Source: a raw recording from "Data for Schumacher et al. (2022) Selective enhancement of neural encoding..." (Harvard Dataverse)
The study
The authors image neurons in primary visual cortex (V1) of awake, head-fixed tree shrews before and after they learn a fine go/no-go orientation discrimination (135 deg rewarded; 112.5 and 90 deg unrewarded), to ask how learning relates to neural coding.

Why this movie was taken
It is the passive-viewing recording after learning, one of four from animal t05 (task and passive viewing, before and after). Two-photon imaging of layer 2/3 neurons with GCaMP6s, brighter when calcium rises. Left: fluorescence (gamma 0.9). Right: dF/F of the same field, black 0.05 to white 1.0, F0 being each pixel's 20th percentile. The excerpt lasts 47.7 s, starting 25 s into a 1061 s recording: 180 frames, 0.2651 s each. No stimulus is logged before 6.0 s; then a 0.5 s grating starts every 1.266 s to the end (33 presentations, each a different stimulus code; orientations unknown). The code at 27.5 s may be a blank (inferred). Pixel size not recorded (paper: 1.19-1.85 µm/pixel). Frames are registered, averaged in fours and smoothed, so fast events are blurred; flickering grain is photon noise, and edge lines can come from registration. Contrast is set per movie, so left-panel brightness is not comparable across movies.

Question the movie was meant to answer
Which V1 neurons, if any, change fluorescence during passive viewing of gratings after training, when, and where in the field?

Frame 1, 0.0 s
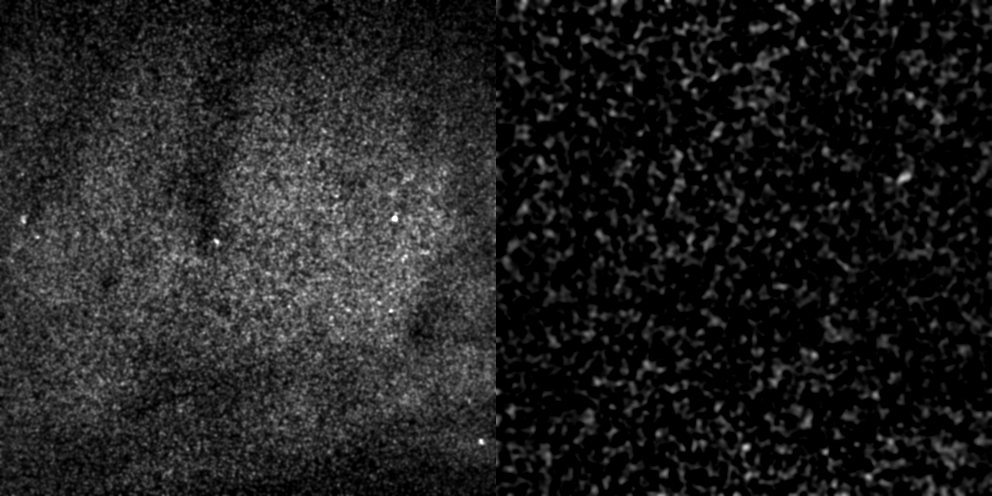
The field holds layer 2/3 neurons of tree shrew V1, which take orientation-tuned input, partly relayed from layer 4, and share it through recurrent excitation and local inhibition. In tree shrews, neighbouring cells tend to prefer similar orientations, forming a columnar map, so a grating should recruit cells in patches, with others taking over as orientation changes. When a neuron spikes, calcium enters through voltage-gated channels and binds GCaMP6s; fluorescence rises over a few hundred milliseconds and decays over a second or more, so responses to gratings 1.266 s apart can overlap. The experiment asks which cells respond when this trained animal merely views gratings, with no choice to make.

At present no grating has been logged, and the population looks quiet: dF/F is mostly photon grain, with no clear group of active somata. One brighter spot in the right-hand part of the field could be a spontaneously active cell or process, but a single frame cannot separate that from noise. The few intense puncta in the raw image mostly lack a matching dF/F rise, so they probably reflect high resting fluorescence, from strong expression or autofluorescent material, rather than current firing. The dark strip and patches are probably shadows of blood vessels, where activity would be harder to detect.

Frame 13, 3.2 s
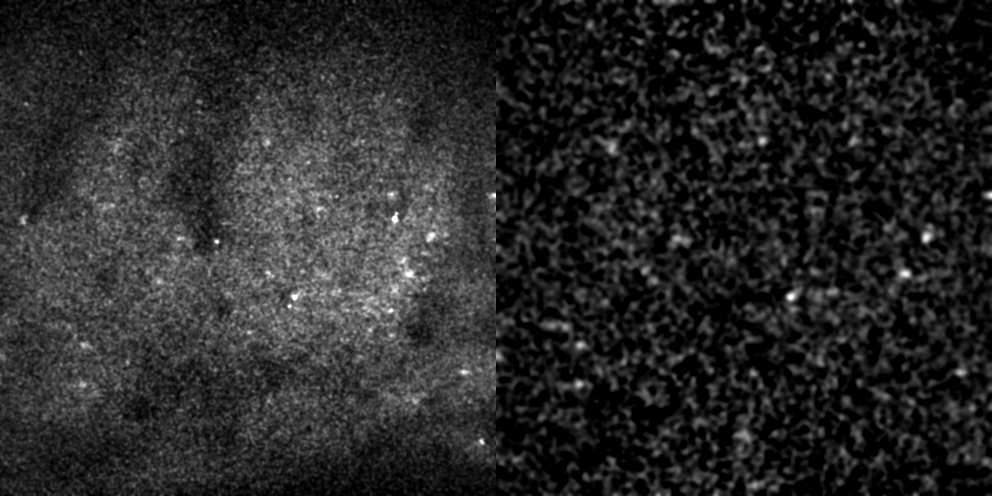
Several scattered layer 2/3 neurons, and the neuropil around them, have just raised their calcium nearly together, with no grating logged. The population stayed quiet through 2.7 s, then by 3.2 s roughly half a dozen or more compact, soma-like spots brightened in both raw fluorescence and dF/F, most strongly in the central and right-hand field. An onset within about half a second suits GCaMP6s reporting spike bursts. Diffuse signal between the cells also rose strongly, and about equally in every quarter of the field, so axons and dendrites were probably engaged everywhere rather than in one domain.

Such co-activation probably reflects shared input: spontaneous recurrent activity, an arousal change or eye movement, or an unlogged change on the screen. In mouse V1, neuropil fluctuations that are independent of the stimulus are likewise coherent over at least 200 µm (PMC5519560). A brief focus shift is less likely, because the constant bright puncta hold steady and the tissue stays aligned. The active cells are dispersed, so nothing here identifies an orientation domain.

The earlier right-hand spot stayed visible for about a second and then faded, favouring a small decaying transient over single-frame noise.

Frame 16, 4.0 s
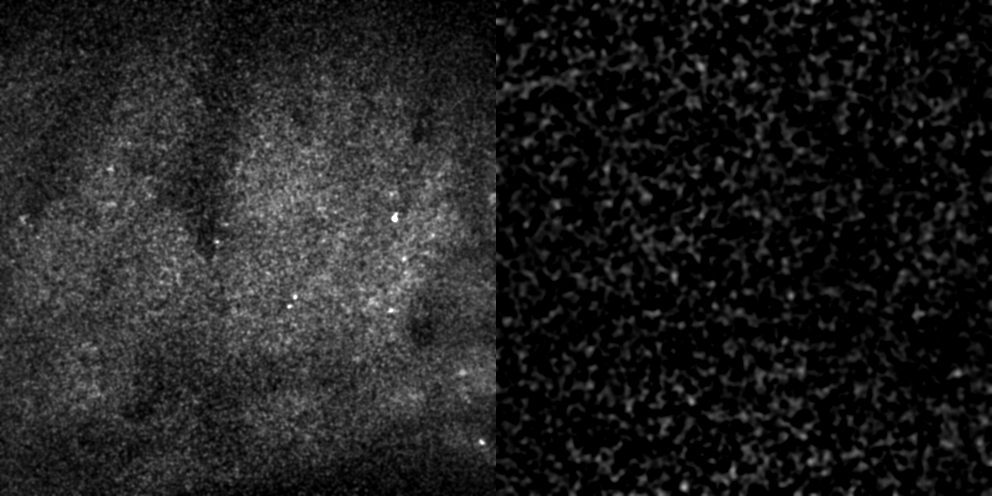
The layer 2/3 cells that brightened together are returning to baseline, so whatever drove them was brief. Several active cells were still bright at 3.5 s, though the one nearest the right edge of the main group had already weakened; most fell sharply by 3.7 s, and by 4.0 s only a faint trace of the central cell remained. The diffuse neuropil signal sank with them, to half its peak by 4.0 s, with no new group of cells taking over.

Firing has probably stopped, leaving pumps and exchangers to clear calcium and GCaMP6s to release it. In mouse layer 2/3, the GCaMP6s response to a single spike decays in about 0.55 s (PMC6664352), so a loss at this pace needs no other cause when the transients are small and soon reach the noise. The central cell, the strongest of the group, takes about a second to halve, and others go faster, as expected if they fired fewer spikes or stopped sooner. The tissue stays aligned and the bright resting punctum on the right is steady, so focus movement is an unlikely explanation. With no grating logged, this is not evidence of orientation tuning.

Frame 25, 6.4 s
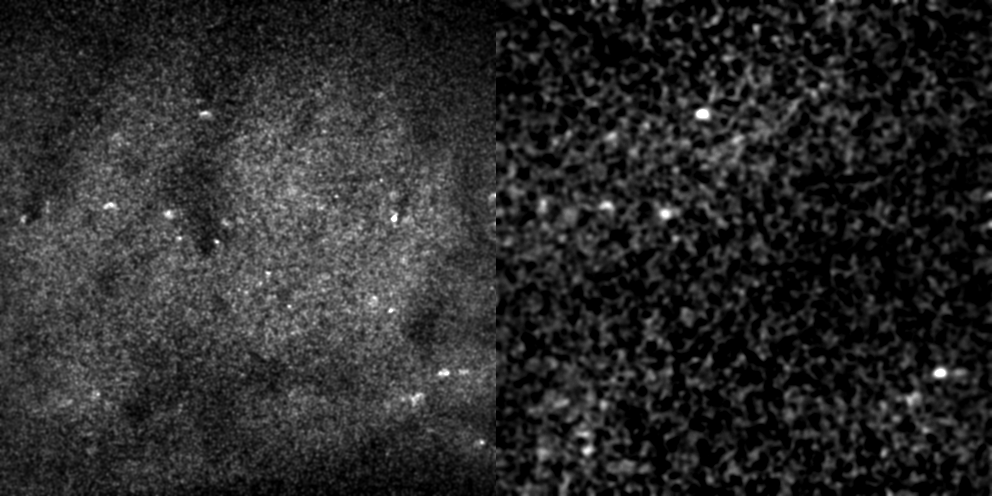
A set of layer 2/3 neurons begins responding to the first grating, logged at 6.0 s. The population stayed at baseline through 5.9 s; within a few tenths of a second of onset, by about 6.1 s, the first cells near the lower right and lower left edges and high along the vessel shadow were rising, and by 6.4 s compact spots were bright in both raw fluorescence and dF/F there and to the left of the shadow. Diffuse signal rose too, mainly in the upper and left field, as neuropil would if local axons and dendrites were active. The delay suits visually driven spiking followed by GCaMP6s's rise.

The central and right-hand cells that led the 3.2 s event are not clearly recruited, and this time the neuropil signal is regional instead of uniform, so this looks like a different set, possibly favouring this grating's orientation. One presentation cannot establish tuning, however. The tissue stays aligned through the onset, so a startle movement is an unlikely cause; the doubled look of the main lower-right spot comes from a second active structure lying beside it.

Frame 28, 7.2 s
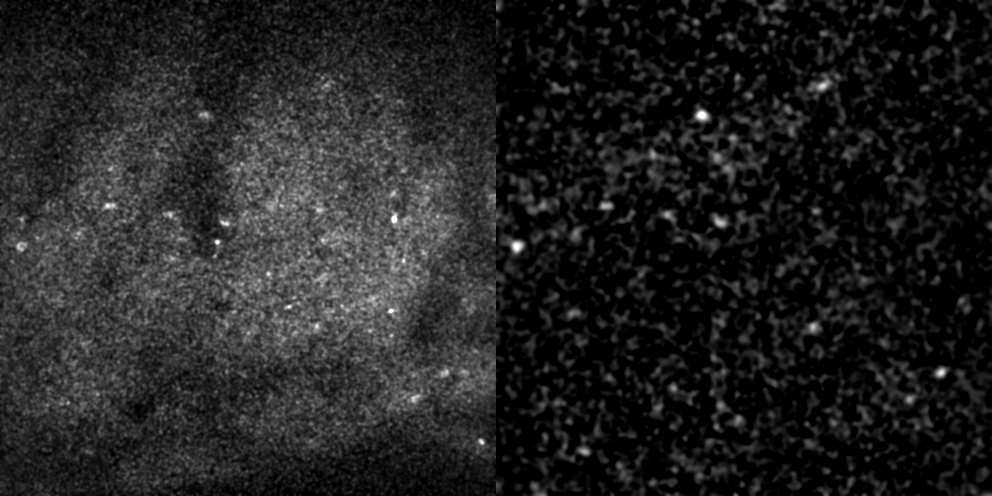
The first grating's response is now decaying cell by cell, which makes calcium a better explanation than movement for the cells that stayed lit. The neuron high along the vessel shadow held its dF/F through 6.9 s and has only begun to dim, and the one left of the shadow's lower end stayed strong until 6.9 s and then dropped. The lower-right cell faded more gradually. These staggered declines suit GCaMP6s clearing after a brief burst, with firing duration probably differing between cells. The diffuse neuropil signal also sank, suggesting that shared local activity was brief.

A few other cells peaked later. One just right of the shadow and one high to the right were already rising at 6.4 s, so slower or weaker drive from the same grating is the simplest reading. One near the left edge rose only by 6.9 s; its ring-like raw outline suits a soma with GCaMP6s excluded from its nucleus. It brightened before the second grating (about 7.3 s) could drive it, so a response to the first grating's offset at 6.5 s, delayed recurrent input or spontaneous firing could explain it; repeats would be needed to tell.

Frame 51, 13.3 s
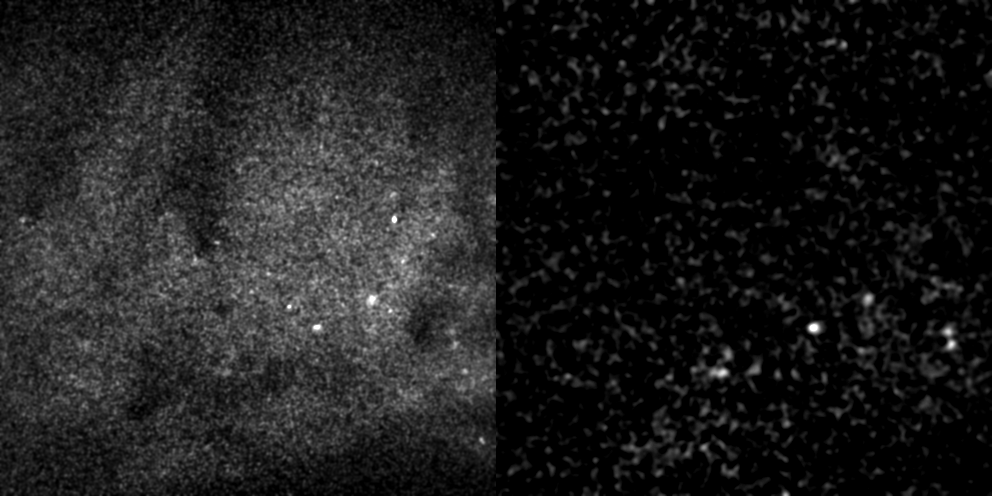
Different small sets of layer 2/3 neurons now take over from one another as gratings change, as expected if each cell responds to only some stimuli. A cell below and right of the field's centre, faint at 7.2 s, is strong at 8.3 s along with a weaker neighbour to its right, probably driven by the second grating (about 7.3 s). Both then give way to a cell left of the vessel shadow at 9.3-10.1 s, joined at 10.1 s by two lower-right cells. Diffuse signal also shifts, from the left at 9.3-10.1 s to the lower field by 13.3 s, hinting at regional neuropil drive, though not mapping an orientation domain.

The cell high along the shadow fires again from about 10.4 s and peaks by 10.9 s, before the fifth grating (about 11.1 s), so the fourth (about 9.8 s) probably drives it. The cell below and right of centre returns by 11.2 s and is still bright at 12.3 and 13.3 s. Fifth and sixth gratings may both drive it, perhaps through broader tuning, while slow GCaMP6s decay adds overlap. Its neighbour, barely active after the fifth, is strong by 13.1 s, so the two overlap without sharing identical responses. Such selective recurrence argues against whole-field movement; tuning remains untested without orientations.

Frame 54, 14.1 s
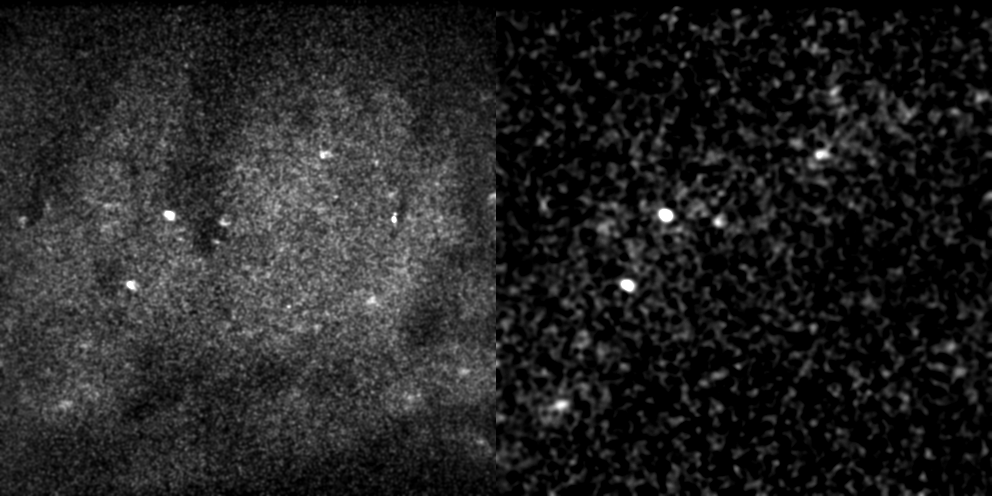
A new set of layer 2/3 neurons has taken over, very probably driven by the seventh grating, which begins at about 13.6 s. Two cells left of the vessel shadow show faint dF/F at 13.6 s, become intense in both raw fluorescence and dF/F by 13.9 s, and hold through 14.1 s. That fast rise and plateau suit a strong spike burst read out by GCaMP6s. A weaker cell just right of the shadow builds more gradually, and two more, one upper right of centre and one lower left, stand out only at 14.1 s. Weaker drive or delayed recurrent input could explain the lag.

Meanwhile the cell below and right of centre falls sharply by 13.6 s and is almost gone by 13.9 s, while its right-hand neighbour and the lower-right pair fade more gradually. The new grating evidently does not sustain them, though the first drop is fast for GCaMP6s, so slight movement, which dims a resting punctum on the right at the same time, may contribute. The recruited cells are dispersed, so they do not outline an orientation domain.

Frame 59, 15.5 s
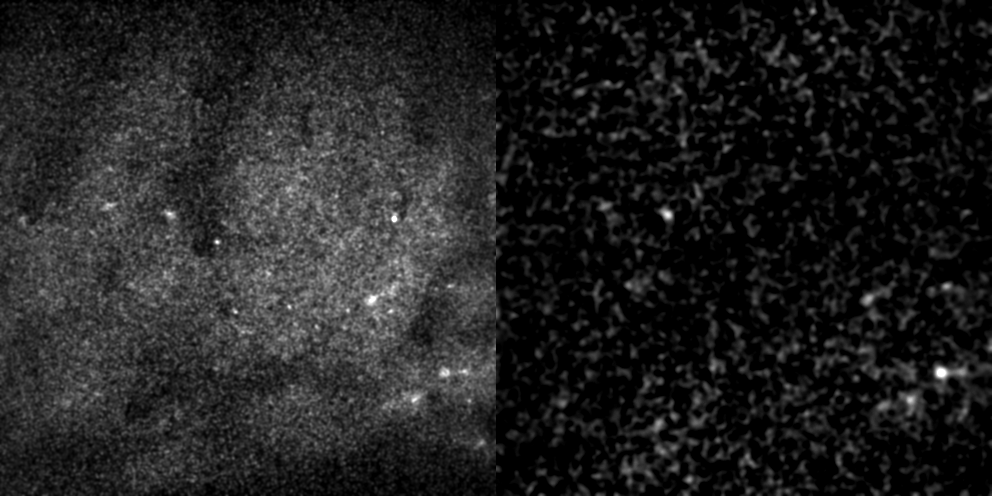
Activity in layer 2/3 passes from the left of the field to the lower right, as the seventh grating's response decays and the eighth, starting at about 14.9 s, recruits other neurons. The two strong cells left of the vessel shadow fall at broadly similar rates, to about half their peak or less by 15.2 s, a pace that suits GCaMP6s clearing; the lower one drops first, at 14.4 s, while the upper one is still visible at 15.5 s. The lower-left cell peaks later, around 14.7 s, is strong until 14.9 s and is largely gone by 15.5 s, so it probably fired later or longer. Small spots beside the upper cell and diffuse neuropil signal last only until about 14.7 s.

A lower-right cell, dark at 14.9 s, is bright by 15.2 s and stronger at 15.5 s, when weaker neighbours join it. That delay fits visual drive. Their proximity suggests shared local input, perhaps similar orientation preference, but one presentation cannot show it. A small movement of the tissue around 14.4 s, which gives the left-hand spots a doubled look, probably exaggerates the lower cell's first drop.

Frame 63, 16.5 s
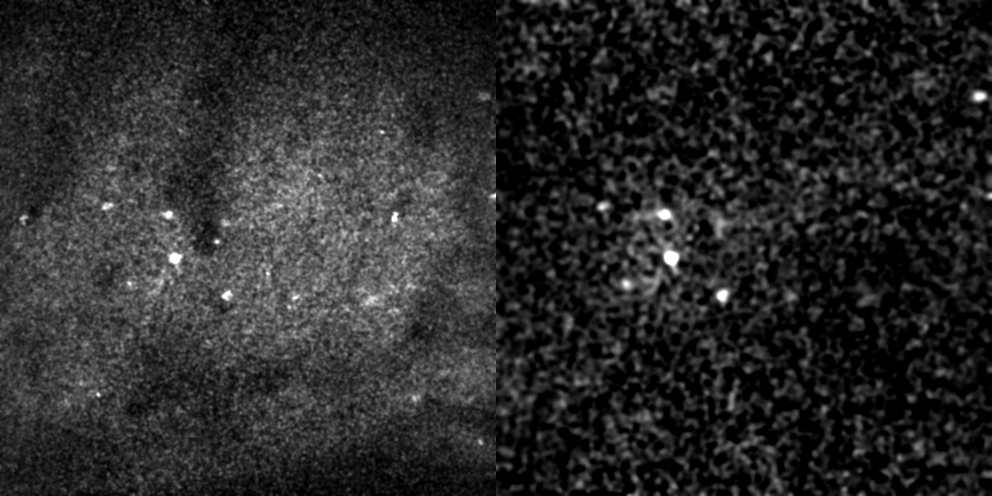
A new group of layer 2/3 neurons around the lower end of the vessel shadow is switching on, very probably driven by the ninth grating, which begins at about 16.1 s. The cell just left of the shadow's end leads: at most a faint spot at 16.0 s, it is intense by 16.3 s. That frame gathers light after the grating's onset, so a strong, short-latency visual burst is enough to explain it. By 16.5 s the cell above it, one below the shadow's tip and a weaker one to the left have joined, along with diffuse neuropil signal. The upper cell had faded by 16.0 s, so this is fresh firing rather than residue of its earlier response.

The clustering suggests shared local drive, perhaps similar orientation preference, but a cell near the far right edge also lights up. The eighth grating's lower-right group fades stepwise from 15.7 s and is no longer conspicuous by 16.3 s, as calcium clears. The bright resting punctum on the right stays steady, which argues against focus movement.

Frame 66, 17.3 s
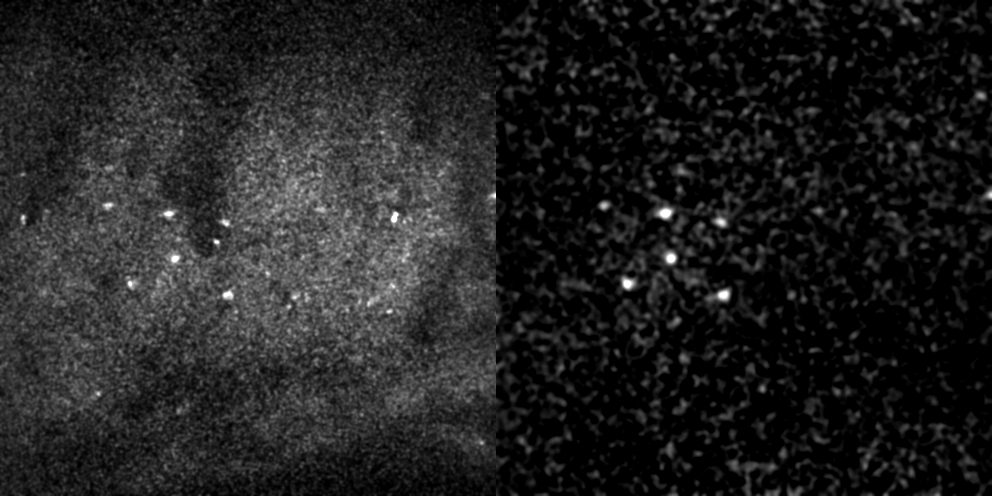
The ninth grating's response reaches its full extent and starts to decay, with layer 2/3 cells around the lower end of the vessel shadow peaking at different times. The leading cell is largest in dF/F at 16.5 s and shrinks steadily to 17.3 s. The cell below and left of it, weak at 16.5 s, is intense by 16.8 s and holds, while the cell right of the shadow rises more slowly and only modestly, levelling off at 16.8-17.3 s as the leader fades. That last cell also lagged after the seventh grating, so weaker or recurrent drive could delay it. It, the upper cell left of the shadow and the lower-left cell respond to both gratings, which may therefore share features; the leading cell responds only to the ninth.

Neuropil signal is highest at 16.5-16.8 s, including faint streaks beside the leading cell that may be its dendrites, and is almost gone by 17.3 s. Synaptic and dendritic activity probably subsided after the grating ended (about 16.6 s), leaving slowly clearing somatic calcium. The far-right cell fades too. None of this is attributable to the tenth grating, which is only about to start.

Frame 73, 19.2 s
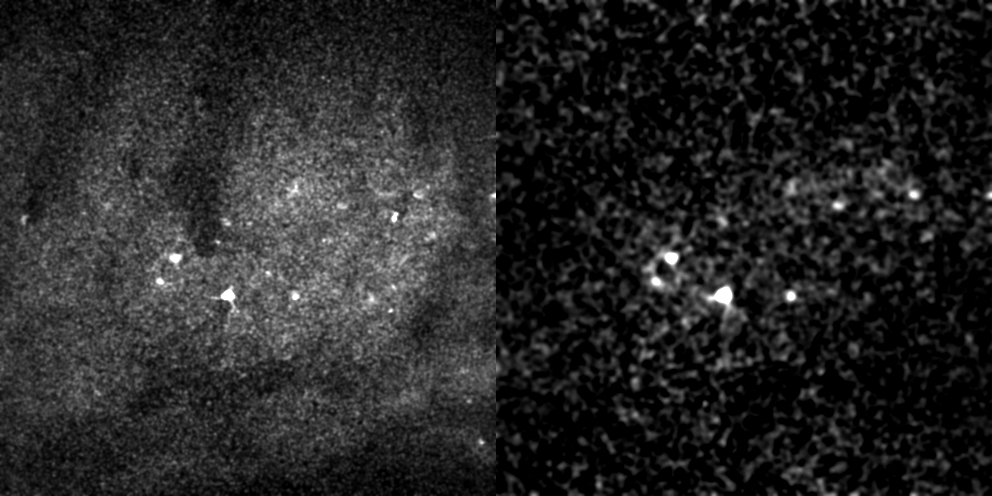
One layer 2/3 neuron, below the vessel shadow's tip, now dominates. After the tenth grating (about 17.4 s) its soma brightens by 17.6 s and stays strong through 19.2 s. By 17.9 s thin processes extend from it, so calcium has probably risen in its proximal dendrites, perhaps as somatic spikes back-propagate. The processes fade by 18.7 s and reappear at 18.9 s, and raw fluorescence of the soma, which does not saturate, sags and then rises by about a third over the same interval, so the eleventh grating (about 18.7 s) very probably makes it fire again. This below-centre neuron already belonged to the ninth grating's group, and it is a different cell from the one below and right of centre that was active until 13.3 s. The neighbour to its right, visible from 17.9 s and strong after 18.7 s, is the central cell that led the 3.2 s event.

Other cells are more selective. The left-hand members of the ninth grating's group fade by about 18.1 s, and two right-hand cells are active only around the tenth. The eleventh probably re-drives the former lead cell with a different neighbour, plus two upper-right cells amid raised neuropil signal there. That regional rise hints at shared input, but does not establish an orientation domain.

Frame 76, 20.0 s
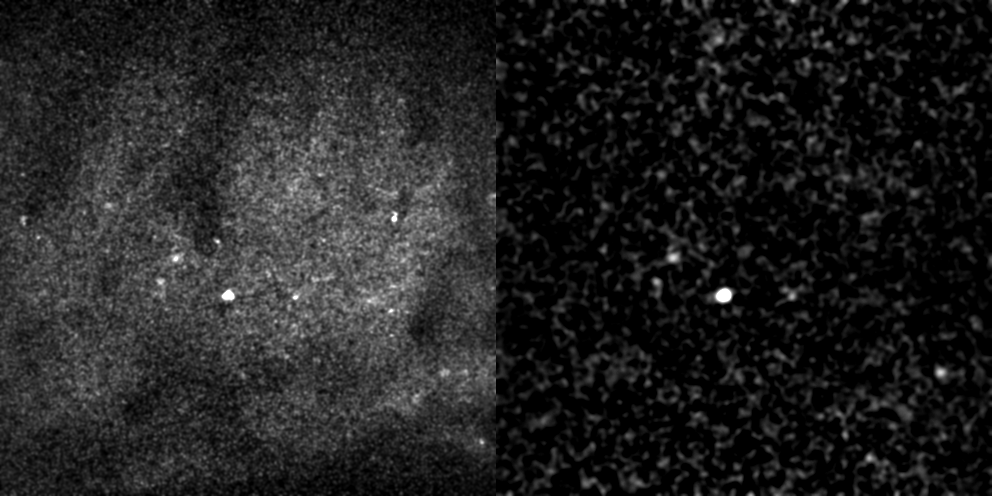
The eleventh grating's response is dying away, leaving the below-centre neuron as much the strongest layer 2/3 cell. Its thin processes weaken by 19.5 s and are lost by 19.7 s, while the soma stays saturated in dF/F and declines only slightly in raw fluorescence. Thin dendrites clear calcium faster because they have more membrane per volume, but their small signal also reaches the noise sooner.

The grating ended at about 19.2 s, and the other cells fall at different rates. The upper-right pair and the neuropil around it are already weak at 19.5 s and almost gone by 20.0 s. The two cells left of the shadow dim steadily, as GCaMP6s clearing predicts. The below-centre cell's right-hand neighbour holds until 19.5 s and then begins to fade, losing about a quarter of its signal by 20.0 s, so its decline is gradual too.

A cell near the lower-right edge appears at 20.0 s. The twelfth grating began at about 19.9 s, so this is probably the start of its response, although one frame cannot exclude spontaneous firing.

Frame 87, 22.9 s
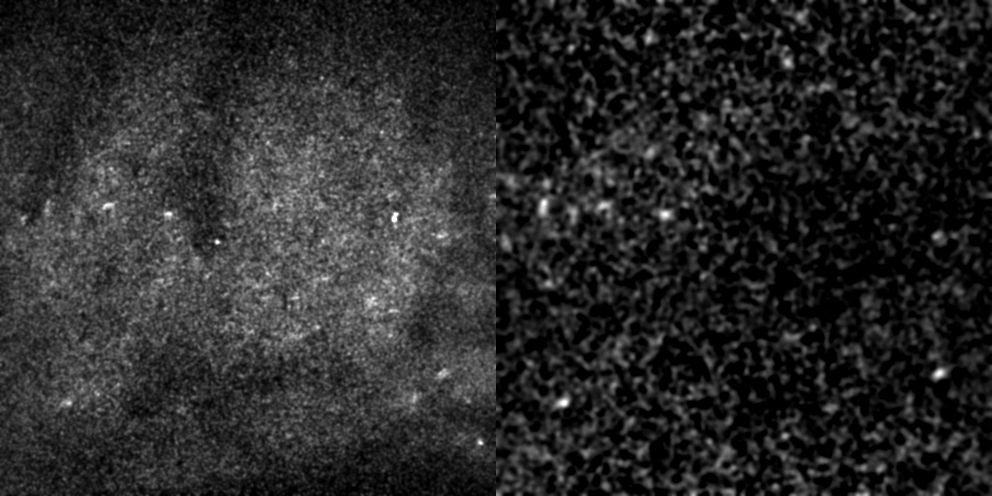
Three successive gratings recruit three largely different sets of layer 2/3 neurons. The twelfth (from about 19.9 s) drives a lower-right group: the cell emerging at 20.0 s is intense by 20.3-20.5 s, with two neighbours and local neuropil, then falls to about half its peak by 21.3 s. The below-centre neuron gets no visible re-drive and decays through 21.1 s, a pace that suits GCaMP6s clearing.

After the thirteenth (about 21.2 s), a cell just below and right of that neuron's right-hand neighbour rises from 21.3 s and is strong from 21.6 to 21.9 s, amid raised lower-right neuropil. Its position matches the cell below and right of centre that was active at 8.3 and 11.2-13.3 s. The neighbour fires too, now without the below-centre neuron, so their responses are separable. The neighbour is nearly gone by 22.4 s, the other cell by 22.9 s.

The fourteenth (about 22.5 s) probably recruits cells left of the vessel shadow, one lower-left cell and the lower-right cell again. Neuropil signal also rises strongly on the left, while the tissue stays aligned, so movement is not needed to explain the change.

